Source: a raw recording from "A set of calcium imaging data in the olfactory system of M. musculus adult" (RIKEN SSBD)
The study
The authors use in vivo two-photon GCaMP imaging in adult mice to compare activity during nasal airflow and during odors at several dilutions, in sensory neurons, their axon terminals in glomeruli, and mitral/tufted cells.

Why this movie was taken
It is one trial of a concentration series that also includes octylamine dilutions and a no-odor blank. The mouse is tracheotomized, with artificial sniffing, one cycle per 0.6 s (inferred). The odor is 'Pna', probably phenethylamine, at 1:300 (read from the file label). Cells are mitral/tufted, probably their dendrites in glomeruli (inferred), with GCaMP3 (brighter when calcium rises). Both panels show the same 509 x 24 µm strip, 0.66 µm per pixel. Top: fluorescence in gray. Bottom: dF/F against the mean of 48-53 s: black no change, red +30%, yellow +80%, white +150% or more, blue -25%, cyan -50%; 4 µm blur, detector offset not subtracted. There are 207 frames, 0.106 s apart, each the mean of 3 scans, covering 48.0-69.8 s of a 73 s recording. Odor onset was not recorded; about 55 s is inferred from sampled trials of the series. No motion or bleaching correction.

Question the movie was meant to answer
Does fluorescence in this strip change during the odor trial or with the sniff cycle, and if so where, when and in which direction?

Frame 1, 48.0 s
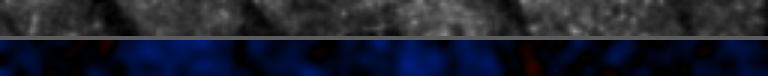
Mitral and tufted cells, the output neurons of the olfactory bulb, each send an apical dendrite into a glomerulus, where axons of sensory neurons sharing one odorant receptor excite them with glutamate. This strip probably crosses several such dendritic tufts: speckled GCaMP3-bearing neuropil is divided by narrow, oblique dark gaps that could be glomerular borders or blood vessels. Depolarization opens calcium channels and NMDA receptors, and the calcium that enters brightens GCaMP3, while periglomerular and other inhibitory interneurons limit the response. From other work, sensory neurons also respond to the mechanical force of airflow, so artificial sniffing can drive the bulb rhythmically without odor. The trial asks what the probable phenethylamine adds to that drive, and whether it excites or suppresses particular glomeruli.

The odor has probably not arrived, so the tufts should be under airflow drive alone. Their calcium sits modestly below the 48–53 s average in several broad patches, most clearly two wide stretches of neuropil, and near average elsewhere. Such grouped dips would fit a trough between sniffs, but one frame cannot separate that from slow drift. The small rise beside one dark gap lies where signal is weak, so slight tissue movement could produce it.

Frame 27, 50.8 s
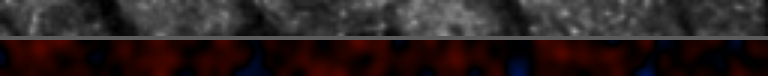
The mitral/tufted tufts pulse with the artificial sniff before any odor is expected. Across the strip calcium rises and falls every 0.6 s, with troughs near 48.6, 49.2, 49.8 and 50.4 s and a peak between each, so the dip at 48.0 s was one trough of this cycle rather than slow drift. Airflow probably drives it: in other work, airflow alone activates sensory axons in about half of glomeruli, by amounts that differ among them (PMC13116878). Traces of odor in the air could add to it.

The swing is about 8–10% either side of average in the tuft between the first two dark gaps and in the bright tuft before the last broad gap, and roughly half that elsewhere, as expected if glomeruli differ in airflow sensitivity. The tuft beyond the first gap, at the strip's end, peaks slightly late, by about 0.05 s, which suggests slower input or a later sniff phase there. The strip barely slides sideways with the sniff, so lateral movement is not the cause; a small movement in depth remains possible.

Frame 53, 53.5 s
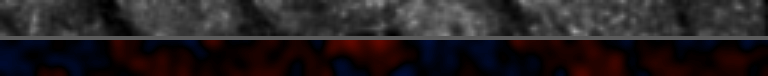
The mitral/tufted dendrites still appear to be driven by airflow alone: nine presumed sniffs into the recording, their calcium keeps the same 0.6 s pulse, with no sustained response. Each cycle returns to the same mean, and the swing neither shrinks nor builds, so neither adaptation to the airflow nor bleaching is evident on this time scale. Most tufts rise and fall together, as expected if one airflow reaches all their sensory neurons.

The tuft between the first two dark gaps has the largest pulses, reaching about 12% above baseline at 53.1 s and falling about 7% below it at 53.4 s. Its airflow-driven input is probably the strongest, or the least inhibited. The quick return belongs to the sniff cycle and argues against the start of an odor response, which is expected only around 55 s. The late-peaking tuft at the strip's end keeps its small lag, so that delay is a stable property of its input rather than noise.

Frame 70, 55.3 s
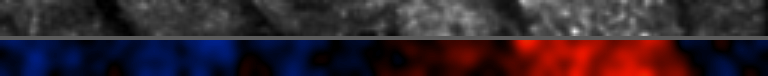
One glomerulus now appears to respond to the odor. Between 55.2 and 55.3 s, calcium in the speckled tuft beyond the last broad dark gap jumps from slightly below baseline to about 22% above it on average, far beyond its usual 4–5% sniff swing. The rise fills the tuft and stops near its dark borders, and its bright puncta intensify in place, which argues against tissue movement. Probably, sensory axons whose receptor binds phenethylamine are releasing glutamate onto the mitral/tufted dendrites that share this glomerulus, depolarizing them together. The timing fits the inferred onset near 55 s, but one frame cannot show whether the response will last.

The bright tuft before the gap rises more weakly, to about 6%, perhaps from lower receptor affinity, blur from its neighbor or its ordinary sniff pulse. Most tufts farther away lie below baseline, but a sniff trough is due just then, one cycle after the dip at 54.6 s, so the normal rhythm explains the dip without lateral inhibition.

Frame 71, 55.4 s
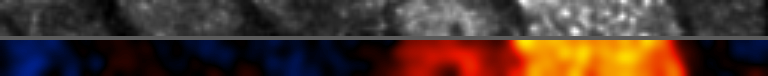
The responding glomerulus is still being recruited: within about 0.1 s, calcium in its tuft nearly triples its gain, from about 22% to 60% above baseline, across its whole width. A rise this fast and shared suggests synchronized sensory input, probably amplified within the glomerulus. In other work, external tufted cells, gap junctions and glutamate spillover make sister mitral/tufted cells depolarize together. GCaMP3 lags calcium, so the underlying depolarization was probably faster.

The bright tuft before the gap now responds too, reaching about 22%, more than twice its usual sniff peak. A weaker band separates it from its neighbor, so blur, suggested earlier, is no longer a sufficient explanation; it probably receives its own, weaker or later input. A small dark spot inside it stays near baseline, as expected for an unlabelled vessel or cell body.

The distant tufts are due for a sniff peak but miss it: the tuft between the first two gaps stays about 1% below baseline where it reached 9–12% on earlier sniffs. One missed pulse could be the first sign of lateral inhibition or of reduced sensory drive.

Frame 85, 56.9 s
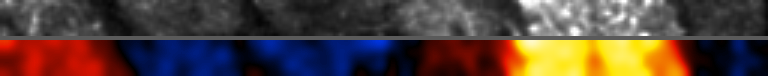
The strongly responding glomerulus holds its excitation across successive presumed sniffs. Its tuft climbs to about 125% above baseline at 56.0–56.1 s, eases to 92% at 56.4 s, recovers to 113% at 56.7 s and eases again by 56.9 s. The peaks lie about 0.6 s apart, as expected if each inhalation renews sensory input before GCaMP3 has decayed. The weak neighbor pulses in step, between about 25% and 5%. In a no-odor trial of the same strip it pulses at least as strongly in this period, so its response need not be to phenethylamine; the first responder gains only about a third there.

A third tuft, at the opposite end, joins late: it rises slightly at 56.1–56.3 s, drops back, then reaches 25–30% at 56.8 s. Lower receptor affinity, still-rising odor concentration or slower circuit recruitment could explain the delay.

The remaining tufts are suppressed. The one beside the late tuft peaks at or just below baseline instead of about 10% above it; the middle stretch stays 5–9% below with a much smaller pulse, and the strip beyond the first responder flattens. None of them falls in the no-odor trial. Lateral inhibition could do this, as could weaker sensory drive: in other work, suppressed mitral/tufted calcium nearly always came with reduced glutamate input (PMC8059884).

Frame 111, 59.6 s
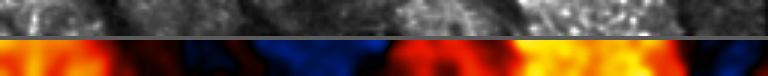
The two strongest glomeruli are diverging: the first responder's calcium declines while the late tuft at the opposite end is still recruited. On successive sniff peaks the first falls from about 113% to 89%, 76% and then more slowly to 68% above baseline by 59.6 s, while the late one climbs from 25% to 33%, 38%, 41%, 46% and finally 57% at 59.7 s. Opposite trends argue against movement or bleaching as the cause. Sensory adaptation or GABA-mediated presynaptic inhibition probably trims the first; slower receptor activation or circuit recruitment could feed the second.

The weak neighbor is almost purely phasic, reaching 21–25% on every sniff and returning nearly to baseline about 0.3 s later. The late tuft peaks up to 0.1 s after it, more than before the odor, which suggests a later sniff phase or slower input.

The middle stretch stays 6–10% below baseline throughout, with its sniff pulse reduced to about a third of the pre-odor swing. The tuft beside the late one still pulses, but about 7% lower than before, with peaks near baseline. Their loss has now outlasted six sniffs, so inhibition or reduced input is more plausible than one unusual trough.

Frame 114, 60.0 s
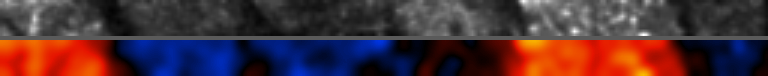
The mitral/tufted tufts are probably between inhalations: with less glutamate arriving, pumps clear dendritic calcium and GCaMP3 dims over about 0.4 s. The first responder falls steadily from nearly 70% to about 40% above baseline, and its weak neighbor loses its whole 25%, repeating its phasic behavior. The late tuft at the opposite end falls from 57% to about 35%, but it and its bright vertical process peak at 59.7 s, when the others are already falling. It has lagged in this way on the preceding sniffs too, so slower input or a slightly later sniff phase is likely.

The tuft beside the late one sinks from baseline to about 13% below it. The middle stretch, already 6–7% below, falls only 2–3% further, and the strip beyond the first responder does not change. A shift in depth should dim every tuft by a similar fraction, yet these hardly dim while the others lose 14–19% of their brightness, so tissue movement is an unlikely main cause. The flattened middle stretch instead seems to have lost most of its sniff drive.

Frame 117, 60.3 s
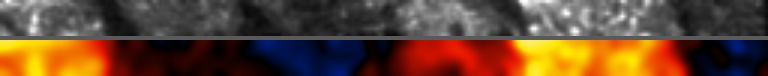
A new inhalation has probably renewed the sensory input, and calcium in the mitral/tufted dendrites rebounds within about 0.3 s. The first responder climbs from about 40% to 66% above baseline, and its weak neighbor returns from baseline to about 22%. This rise comes roughly 0.6 s after the previous one, as sniff-locked drive predicts.

The tufts do not rebound in unison. The weak neighbor is already rising at 60.1 s, whereas the late tuft at the opposite end is slightly lower then and rises mainly by 60.2–60.3 s. This repeats its lag on the previous fall, strengthening the case for a later sniff phase or slower input and arguing against a shared depth shift as the whole cause. The late tuft now reaches about 60%, and more along its vertical process, so its recruitment continues, while the first responder's decline has nearly paused.

The tuft beside the late one returns to about 4% above baseline, still short of the 9–12% it reached on each sniff just before the odor, and the middle stretch stays below baseline with only a small pulse. Local inhibition or reduced input therefore persists in both.

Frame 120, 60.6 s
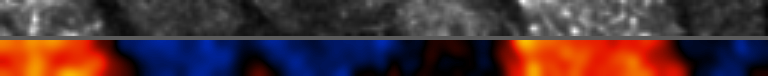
The mitral/tufted tufts enter another trough, probably because glutamate release wanes between inhalations and dendritic calcium is cleared. It comes about 0.6 s after the trough at 60.0 s, adding one more cycle at the expected sniff period. The first responder dims steadily from 66% to about 38% above baseline, matching its last trough, so its slower decline, probably adaptation or presynaptic inhibition, remains nearly paused. The weak neighbor again loses all of its 22%.

The late tuft at the opposite end holds its peak at 60.4 s, while the others already fall, and drops mainly by 60.6 s, to about 44%, a higher trough than the last. Its lag now recurs on two falls and the rise between them, favoring a later sniff phase or slower input over a shared depth shift.

The tuft beside it sinks from just above baseline to 11% below, but the already low middle stretch falls only about 5% further. That stretch pulsed clearly with airflow before the odor, so its weak modulation now probably reflects ongoing inhibition or reduced sensory input rather than an insensitivity to airflow.

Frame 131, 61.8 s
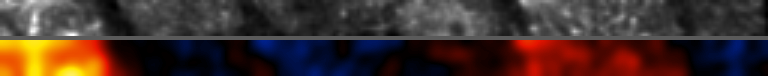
The two strong glomeruli swap rank: the first responder loses its sniff-driven excitation while the late tuft at the opposite end surges. At 60.8–60.9 s both stand near 63% above baseline, and both then ease. On the next inhalation the late tuft jumps to 88% at 61.5 s, beyond 100% along its vertical process, while the first rebounds only from 29% to 38% and sinks to 15% by 61.8 s. The weak neighbor still pulses to about 22% at both peaks, so inhalations continue, and general bleaching or depth drift cannot explain the failure.

The tuft beside the late one reaches 16% on that same sniff, above its highest pre-odor peak, after staying near or below baseline during the odor. Three glomeruli changing together suggest that their common input has changed, probably as odor delivery ends. In the octylamine trials and the no-odor trial of this strip, the late tuft also gives a bump about 6.2 s after the first stimulus-linked rise, as here, so a valve or flow change is likely. Adaptation may add to the first responder's loss.

The middle stretch remains below baseline, so its suppression has not yet lifted.

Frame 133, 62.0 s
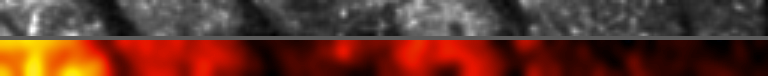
Tufts that stayed near or below baseline during the odor now share a strong calcium rise, while the first responder nearly shuts off. Within about 0.2 s, the tuft beside the late one climbs from baseline to 25% above it, and the weak neighbor does the same from 3%. The middle stretch turns positive, by up to 13%, more than on any pre-odor sniff, and the strip beyond the first responder regains a small pulse. The rise comes about one sniff period after the last peak, so a new inhalation probably drives it.

The first responder instead falls from 15% to 7% above baseline, against its neighbors, which argues against a shared depth shift alone. Release from lateral inhibition as its output falls could boost the others, as could return of sensory input that the odor had suppressed, rebound or stronger airflow drive. All the suppressed regions recover on one sniff, which bleaching could not do.

The late tuft stays near 60% without a clear rebound. With its growth halted too, the end of odor delivery remains the simplest common cause, with slower clearance or deactivation there.

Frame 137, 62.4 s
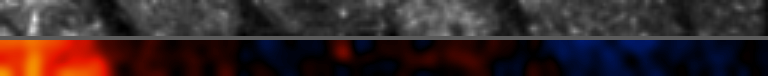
Between presumed inhalations, the mitral/tufted tufts lose most of their shared excitation. The tuft beside the late one and the weak neighbor peak at 62.1 s, at about 29%, then fall to about 4% by 62.4 s. Waning glutamate release and calcium clearance can produce this: GCaMP3 transients have fallen in about 0.2 s in other cells (PMC4630588), so the speed does not require tissue movement. The trough still lies above the pre-odor troughs, 8–10% below baseline, so these tufts keep some added excitation between sniffs.

The first responder stops rebounding: it slips from 6% to about 2% while the others fall from their peak, then to about 4% below baseline, within its ordinary pre-odor range. It may simply have lost its odor-driven input, and lingering inhibition is not yet needed.

The late tuft does rebound, to 72% at 62.1 s and nearly 100% along its vertical process, so its activity is not yet collapsing. It then eases to about 38% by 62.4 s, alone in keeping a strong response through the trough, probably through slower deactivation or continuing input.

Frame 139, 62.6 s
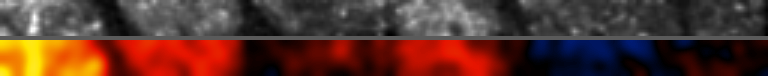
A new inhalation has probably re-excited most of the mitral/tufted tufts, while the first responder stays silent. Within about 0.2 s, calcium in the weak neighbor and in the tuft beside the late one climbs from about 4% to 24–28% above baseline, roughly 0.6 s after their last peak. The late tuft rebounds with them, from 38% to 62%, and the middle stretch reaches about 11%.

The tuft beside the late one has now pulsed this strongly on two successive presumed sniffs, from a baseline raised above its pre-odor level. Its airflow drive is probably enhanced, it is released from inhibition, or it has a late odor response; release could simply amplify each inhalation.

The first responder remains about 4–5% below baseline while tissue on both sides brightens. Before the odor it pulsed by only 4–5% itself, so the missing pulse is small. Local inhibition or adapted sensory input fits it better than a shared depth shift.

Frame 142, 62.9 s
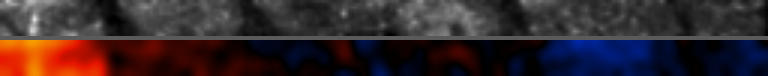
The mitral/tufted tufts enter another trough, and the late tuft's response is now waning. Its last three peaks have slipped from 88% to 72% and then 63% above baseline, and it falls to about 39%, level with its trough at 62.4 s. Declining odor, receptor deactivation or adaptation could each lower its drive from sniff to sniff.

The tuft beside it and the weak neighbor dim little at 62.7 s, lose a third to a half of their gain by 62.8 s and are almost at baseline by 62.9 s. This graded fall, about 0.5 s after the last trough, fits waning glutamate release and calcium clearance between inhalations better than a sudden movement.

The first responder deepens slightly, to about 8% below baseline, while the tissue beyond it and the middle stretch also dip. Most of this is its small sniff trough laid on a baseline that is sinking below the pre-odor level, so an undershoot appears to be starting.

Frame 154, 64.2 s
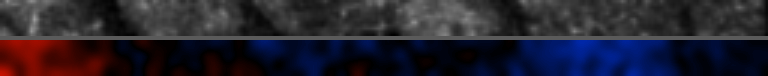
The late tuft is losing its sustained excitation, while most mitral/tufted tufts keep pulsing with the presumed sniffs. Troughs at 63.0, 63.6 and 64.2 s, 0.6 s apart, show its calcium falling from 31% to 15% and 12% above baseline; its peaks drop from 36% to 32%. Waning odor, receptor deactivation or adaptation probably removes its sustained input.

The tuft beside it and the weak neighbor rebound to 29% and 23% at 63.2 s and to 23% and 19% at 63.8–63.9 s, then return to about baseline. The tuft beside it has now pulsed above its pre-odor peaks on four successive presumed sniffs, so enhanced airflow drive or lingering disinhibition fits better than a single brief response. The late tuft now peaks only slightly after its neighbors, so the larger lag during its strong response has shrunk to about its pre-odor value.

The first responder stays 6–10% below baseline with a small pulse, about two thirds of its modest pre-odor swing. A similar undershoot follows its weaker rise in the no-odor trial of this strip, so it does not require phenethylamine. Inhibition, adapted input or local bleaching could each produce it.

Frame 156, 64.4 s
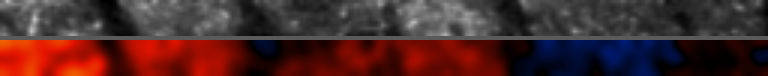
A new inhalation has probably re-excited most of the mitral/tufted tufts, about 0.6 s after the last peak. Within about 0.2 s, calcium climbs from baseline to about 21% above it in the tuft beside the late one, and from slightly below baseline to about 16% in the weak neighbor. The middle stretch rises from just below baseline to roughly 12%, so lasting inhibition there is unlikely. The tuft beside the late one has now exceeded its pre-odor peaks on five sniffs in a row, but the last two are weaker than the 28–29% of the first three, so its enhancement is beginning to fade.

The late tuft reaches about 31%, matching its previous peak and below the one before, so its loss of excitation is slowing but not reversed. It rises by a gain similar to its neighbor's, so its pulse may now be mostly the shared airflow drive, riding on a residual odor response.

The first responder rises about 5%, close to a normal sniff pulse for this tuft, but from a lowered baseline, so it peaks 5% below the pre-odor level. Its response to each inhalation is therefore not abolished.

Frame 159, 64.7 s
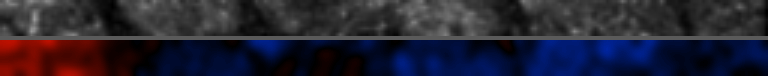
The mitral/tufted tufts fall into another trough, about 0.5 s after the last, probably as glutamate release wanes and dendritic calcium is cleared between inhalations. The tuft beside the late one fades in steps from 21% above baseline to 3% below it, and the weak neighbor from 16% above to 7% below. The neighbor's trough is now almost as deep as before the odor, so its drive is again mainly phasic, with little sustained excitation left.

The late tuft holds about 30% at 64.5 s while the others already fall, then drops to 14%, and alone stays clearly raised. Because it rose with the others on this cycle, slower decay, from lingering input or slow calcium clearance, may now contribute more than a later sniff phase.

The first responder slips back by about 4%, to 9% below baseline, within the size of its usual sniff swing. These unequal fractional losses argue against a uniform depth shift, though some movement could contribute.

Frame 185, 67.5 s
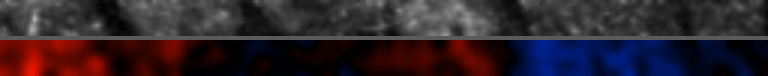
The mitral/tufted network is settling back toward airflow-driven pulsing, with every tuft following the 0.6 s sniff. The late tuft's sustained calcium keeps draining: its troughs fall from 14% above baseline at 64.7 s to about 3–5% by 66–67 s, and its peaks from 22% at 65.0 s to 15–17% from 65.7 s on, strongest along its vertical process at 67.5 s. Residual odor input or slow calcium clearance is probably fading while inhalation still drives it.

The tuft beside it peaks at 17% at 65.0 s, then 14%, and about 10% on the next three sniffs, with troughs 4–8% below baseline. It has thus returned to about its pre-odor swing, so whatever enhanced its airflow drive has worn off over about four seconds. The weak neighbor returns likewise, from about 14% to 8% at its peaks.

The first responder stays 5–12% below baseline, lowest near 66–67.7 s, and pulses by about 2% either side of that level, somewhat less than before the odor. Lasting inhibition or adapted input fits, but so does local bleaching.

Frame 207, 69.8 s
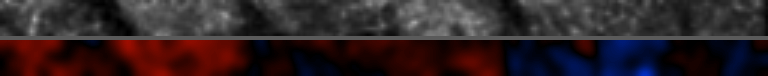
The mitral/tufted tufts are nearly back to airflow-driven pulsing, with the late tuft's odor trace almost gone. Its troughs reach baseline from 68.3 s onward, and its peaks ease from 16% to about 10–12%, only slightly above its pre-odor peaks. Loss of residual receptor input and slow calcium clearance probably explain this.

The tuft beside it and the weak neighbor pulse every 0.6 s, with peaks of about 5–8% and troughs 7–11% below baseline, as before the odor; the movie ends on a peak of about 12% in the tuft beside it, within its pre-odor range. Its enhanced drive has therefore ended, and the common sniff rhythm has outlasted every odor-linked change.

The first responder recovers only partly, from about 12% below baseline near 67.7 s to 5–11% below, the shallower values being sniff peaks. The last frame is one of those peaks rather than a separate recovery. Its early excitation thus ends in an undershoot lasting more than seven seconds, whereas the late tuft simply decays. An undershoot of about 7% persists in this tuft in the no-odor trial as well, so it may follow any raised activity there, or reflect bleaching, rather than phenethylamine itself.

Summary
Mitral and tufted cells receive glutamate from sensory axons in glomeruli, and GCaMP3 reports the resulting calcium in what are probably their dendritic tufts. Before odor (48.0–55.2 s), all tufts pulsed every 0.6 s around a steady baseline, by up to about 10% either way, as airflow drive would produce. At 55.3 s one glomerulus was abruptly excited, reaching about 125% above baseline at 56.0–56.1 s, while the tuft next to it pulsed to 25–30%. A third tuft, at the opposite end, joined around 56.1–56.8 s and climbed to 88% by 61.5 s. Meanwhile the tufts between them, and the strip beyond the first responder, were suppressed by about 3–8%, and the middle stretch lost most of its sniff pulse. Near 61.3–62.0 s, about six seconds after onset, the pattern reversed: the first responder stopped rebounding and sank below baseline, the suppressed tufts recovered on one sniff, and the tuft beside the late one pulsed to 28–29% before fading back over four to five seconds. The late tuft decayed over several seconds. The end of odor delivery probably set this moment.

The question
Yes, fluorescence changes with both, though the cause is only partly settled. Sniff-locked pulses at 0.6 s run through the whole movie, differ in size among tufts and barely involve sideways movement; a small movement in depth cannot be excluded. During the trial there is a fast increase from 55.3 s in the first responder, a slower one at the opposite end, a sustained decrease with flattened pulses in the middle stretch from about 55.5 to 61.8 s, and an undershoot of 5–12% in the first responder afterwards. A no-odor trial of the same strip shows none of the decreases and no sustained late-tuft response, but its first responder rises by up to a third, the weak neighbor pulses to nearly 40%, and an undershoot follows. The strong and late excitations and the suppression are therefore linked to the odor trial, whereas the weak neighbor's response and the undershoot are not specific to it. Odor onset and offset are inferred, and one trial per condition cannot prove that phenethylamine is the cause.

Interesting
1. The two strong glomeruli differ by about a second in onset and by more than five seconds in peak. Different receptor affinity or circuit recruitment could explain it; I am confident of the difference but not of its cause. The late tuft's final jump comes 6.2 s after the first rise, and smaller bumps appear at that delay in the octylamine and no-odor trials, so a valve or flow change probably contributes. Measured odor concentration and imaging of sensory terminals would separate these.

2. Unexcited tufts lose calcium and, in the middle stretch, sniff drive for as long as the odor response lasts, then recover on a single sniff, which excludes bleaching. Lateral inhibition is one cause; in other work, such suppression nearly always came with reduced glutamate input (PMC8059884). Glutamate imaging on the same dendrites, or silencing the first glomerulus, would test it.

3. The first responder ends below baseline for more than seven seconds, but also undershoots after its weaker no-odor rise. Inhibition, adaptation or local bleaching could follow any raised activity there, or residual odor may have reached the no-odor trial. Repeated blanks and a calcium-insensitive reference dye would tell.

